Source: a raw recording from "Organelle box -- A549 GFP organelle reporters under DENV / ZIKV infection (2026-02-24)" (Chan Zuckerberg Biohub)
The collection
Live A549 human lung adenocarcinoma cells, each well carrying one GFP-tagged organelle marker, are imaged in 3D every 6 hours on a spinning-disk confocal in two uninfected wells, a Dengue-virus-infected well and a Zika-virus-infected well. For this marker there are 8 Dengue, 9 Zika and 18 uninfected fields.
This movie: one field of uninfected control well B1. Left panel: GFP-tagged MAP4, a marker for microtubules, as the archive's maximum projection, which may not span the cells' whole depth. Right panel: label-free phase of the same field, one plane, reconstructed from brightfield. Scale 0.352 µm per pixel. There are only 4 frames, at 0, 6, 12 and 18 h after the first; filming began a few hours after virus was added to the infected wells. Cells can move, divide or detach unseen between frames. Fluorescence is reduced in size and shown with gamma 0.7 and fixed contrast; the brightest parts can saturate. Bleaching, drift and focus are not corrected. Fields of one well may overlap and are not independent replicates. Nobody chose this field for what it shows.

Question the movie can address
Without virus, what do the microtubule marker, cell shape and cell number do over 18 h, as a baseline for the infected wells?

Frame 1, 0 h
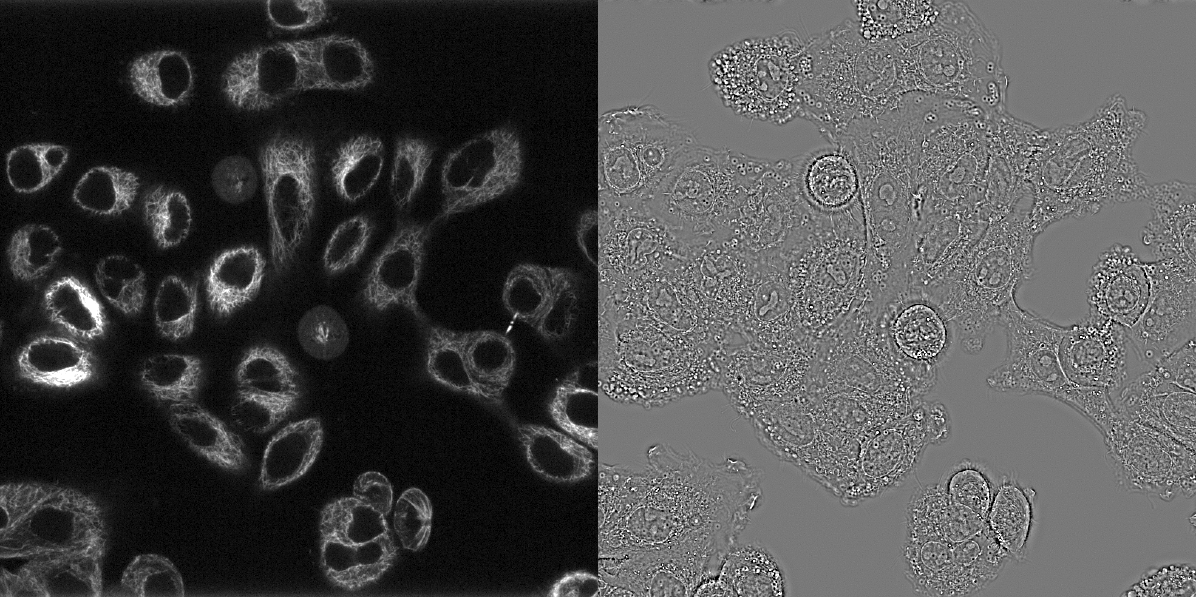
These A549 lung carcinoma cells carry GFP-MAP4, which binds along microtubules and reports the tracks that position organelles, carry vesicles and build the spindle. In other work, Zika virus rearranges microtubules and intermediate filaments into cages around its replication sites [PMC11891074]; this uninfected field shows what the network does without virus.

Most cells are in interphase, with filaments wrapping a nucleus that excludes MAP4. Many networks are already denser on one side of the nucleus, probably where the centrosome and Golgi lie, so a lopsided perinuclear array alone is not evidence of infection. Phase shows cytoplasm spreading well past the labelled filaments in joined epithelial islands; the projection may miss the thin, low periphery, so microtubules need not be absent there. Brightness differs between neighbours, probably through reporter expression.

The population is cycling. Two round cells have lost the interphase array, leaving a faint spindle-like focus in diffuse GFP, which fits mitosis; mitotic Cdk1 phosphorylation is known to lower MAP4's affinity for microtubules [PMC7479186]. Elsewhere, a bright beaded bar about 9 µm long joins two cells, probably the midbody bridge of late cytokinesis. Two other compact, refractile cells in the small separate cluster keep filaments, some bundled beneath the cortex, so they are rounded but not in mitosis; they may be recent daughters or poorly spread. Neither kind of rounding needs virus.

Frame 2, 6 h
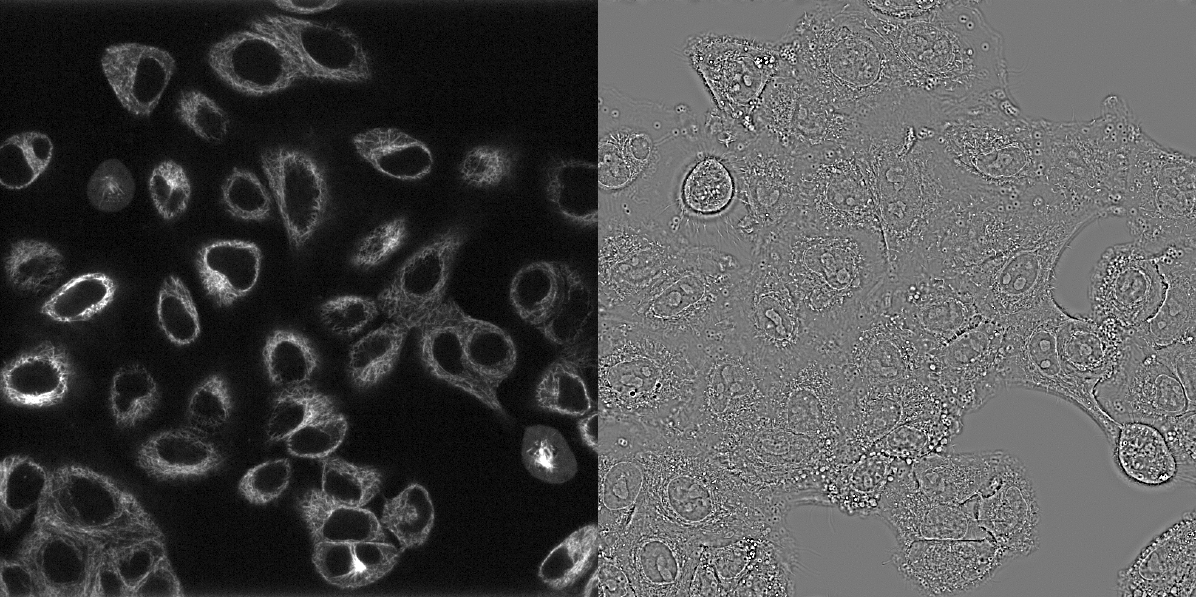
The uninfected cells keep cycling and spreading. Both earlier mitotic cells are gone, and pairs of smaller interphase networks near their old positions are probably their daughters, though six-hour sampling hides the divisions. Two other cells have now rounded up, with diffuse GFP-MAP4 around a central focus. The brighter one is drawn out toward a neighbour, whose own tapering, filament-bearing process reaches toward it in phase and MAP4, so the two probably stayed attached as the cell rounded. The bright bar between the joined pair has gone, which fits completed abscission.

Phase shows the main island merging with the lower-left colony and touching the compact lower cluster, whose two rounded cells have flattened into a sheet with straight junctions. Cells now cover about 80% of the ground, up from about 70%. Division, migration and spreading probably all contribute, so part of any rise in cell number may be cells entering the field.

Interphase arrays remain filamentous, but their densities shift. In one cell of the lower cluster, a dense MAP4 wedge, probably around the centrosome, runs between two nuclear lobes or two nuclei; a cell in the same place already had this paired outline at 0 h. A more central cell has a single nucleus indented beside its dense MAP4. Zika infection is known to bend nuclei into a similar bean shape [PMC8699624], so this shape alone cannot diagnose infection.

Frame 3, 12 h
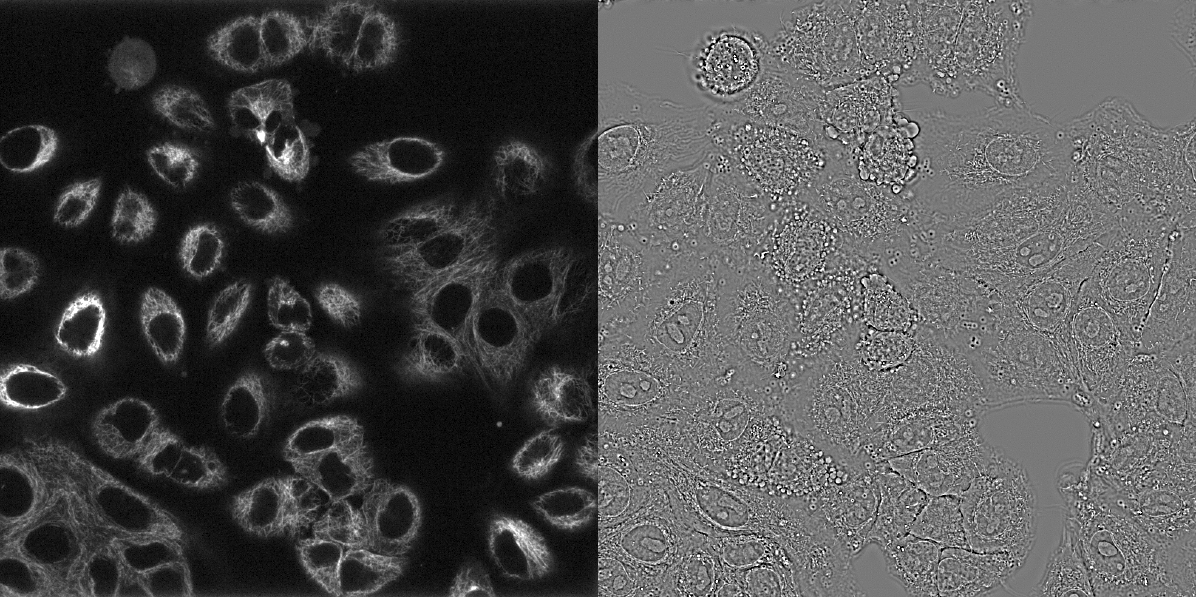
The uninfected population keeps dividing and is closing its gaps, with cells now covering nearly 90% of the ground. Both cells rounded at 6 h have gone; two small interphase cells near the left one's old position are probably its daughters. At the top edge, two large cells have given way to two close pairs with smaller nuclei (in one case a nucleus of about 220 µm² is replaced by two of about 110 and 80 µm²), which suggests both divided unseen. In mid-field, two compact, refractile cells with filamentous arrays are also probably recent daughters.

Another close pair has an intense MAP4 bundle near the contact between its cells. It could be a late cytokinetic bridge, but it continues from a fan of filaments through the cleft between two nuclear outlines in the upper cell and lacks the beaded form of the bridge at 0 h, so a centrosomal bundle is an equal possibility. Blebs on both cells, most on the lower one, carry diffuse GFP without filaments, as expected where membrane detaches from cortex ahead of microtubule growth. Blebbing is known in post-mitotic respreading, but early apoptosis is possible. A newly rounded cell has mostly diffuse MAP4 with a weak, off-centre focus and small surface blebs; mitosis is likely, but death is not excluded.

On the right, cells have spread across the upper gap and narrowed the lower one. Long, splayed filaments in this group probably reflect flattening, so network expansion also belongs to the baseline.

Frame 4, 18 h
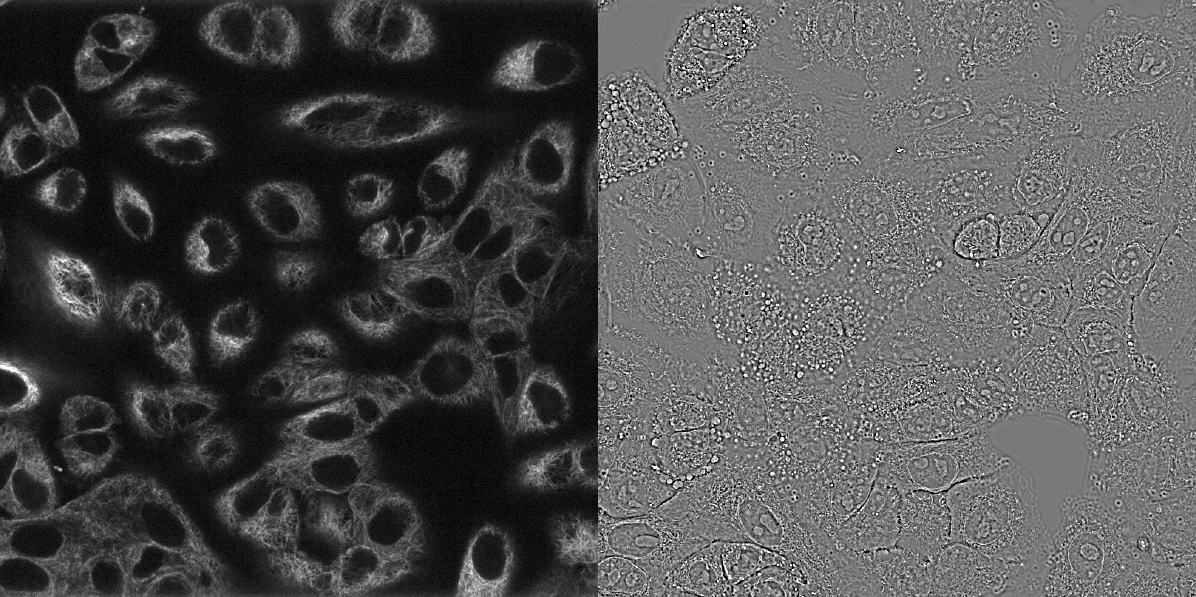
The uninfected population keeps dividing and has nearly closed into a sheet, with cells over about 95% of the ground. The cell rounded at 12 h has given way to a compact pair with filamentous MAP4 around separate nuclei, which favours mitosis over death. Two smooth, compact cells beside the splayed right-hand group are probably new daughters. Near the left-centre, two small cells lie where one larger cell stood, and one has microtubules radiating from a bright focus, probably its centrosome. The blebbing pair is gone without obvious debris; a long, flat pair nearby may be the same cells respread, which would weaken the apoptosis reading, but their identity is uncertain.

Spreading cells have filled most of the upper right and sealed the lower gap into a small enclosed space. One central cell keeps its nuclear indentation packed with MAP4, so that shape can last without virus. The baseline over 18 h is therefore transient rounding, continued division and filamentous, often lopsided arrays, with no field-wide collapse.

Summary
These A549 cells use microtubules as tracks for transport and nuclear positioning, then rebuild them into a spindle at each division. GFP-MAP4 reports the polymer it binds. At 0 h most cells have a filamentous perinuclear array, two are rounded with diffuse MAP4 around a faint focus, and a bright beaded bar, probably a midbody bridge, joins two others. By 6 h the rounded cells and the bar are gone, smaller cells lie near the rounded cells' old positions, and two more cells have rounded. At 12 h another cell is round with a weak MAP4 focus, close pairs have appeared and one pair is blebbing. By 18 h a compact pair with filamentous arrays lies near the last rounded cell's position, which favours division, although six-hour sampling hid each one. Meanwhile the islands spread and merged, leaving one small enclosed gap in the lower right plus open ground at the upper left. Splayed networks became prominent on the right at 12 and 18 h.

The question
The movie answers this partly. All four frames show that interphase networks stay filamentous, often lopsided, with no field-wide collapse. Rounded cells that have lost the interphase array number two, two, one and none, and the appearance of close pairs near several old positions suggests this rounding is mostly mitotic; a few compact, refractile cells keep filaments and are not counted. Phase shows flattening and gap closure, with cells covering about 70, 80, nearly 90 and then about 95% of the ground. By a rough count that includes cells cut by the edge, labelled cells rise from about 44 at 0 h to 65–70 at 18 h; division probably contributes most, but migration and edge crossing are uncounted. Unseen deaths remain possible. One field cannot give the spread between control fields: two other uninfected fields also kept filamentous arrays and filled in, from about 59 to 90% in the same well and 74 to 84% in the other well. MAP4 brightness is not a reliable measure of microtubule amount here. No infected comparison is included.

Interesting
1. Cells in the right-hand group and lower-left colony have long, splayed filaments, while others keep compact perinuclear arrays despite broad cytoplasm in phase. This could reflect cell height, a stable subclone or the projection's limited depth. The difference is clear, its cause uncertain. Full-depth imaging with tubulin staining and clonal tracking would separate these.

2. Some nuclei have an indentation filled with MAP4, notably a central cell at 12 and 18 h; in one cell of the lower cluster at 6 h, and in the upper blebbing cell at 12 h, a MAP4 wedge instead runs between two lobes or two nuclei. Centrosomal microtubules or motors may press on the envelope, or the nucleus may have re-formed that way after mitosis. The association is fairly sure, causation a guess. Pericentrin and lamin labelling, frequent imaging and nocodazole washout would test it.

3. Phase-refractile granules crowd a minority of cells, especially centrally at 18 h. They could be lipid droplets, lamellar bodies or stress vacuoles. Heterogeneity is clear, identity unknown. Lipid-droplet and lysosomal dyes would identify them; since flaviviruses use droplet lipids, infection could then be compared between granular and smooth cells.

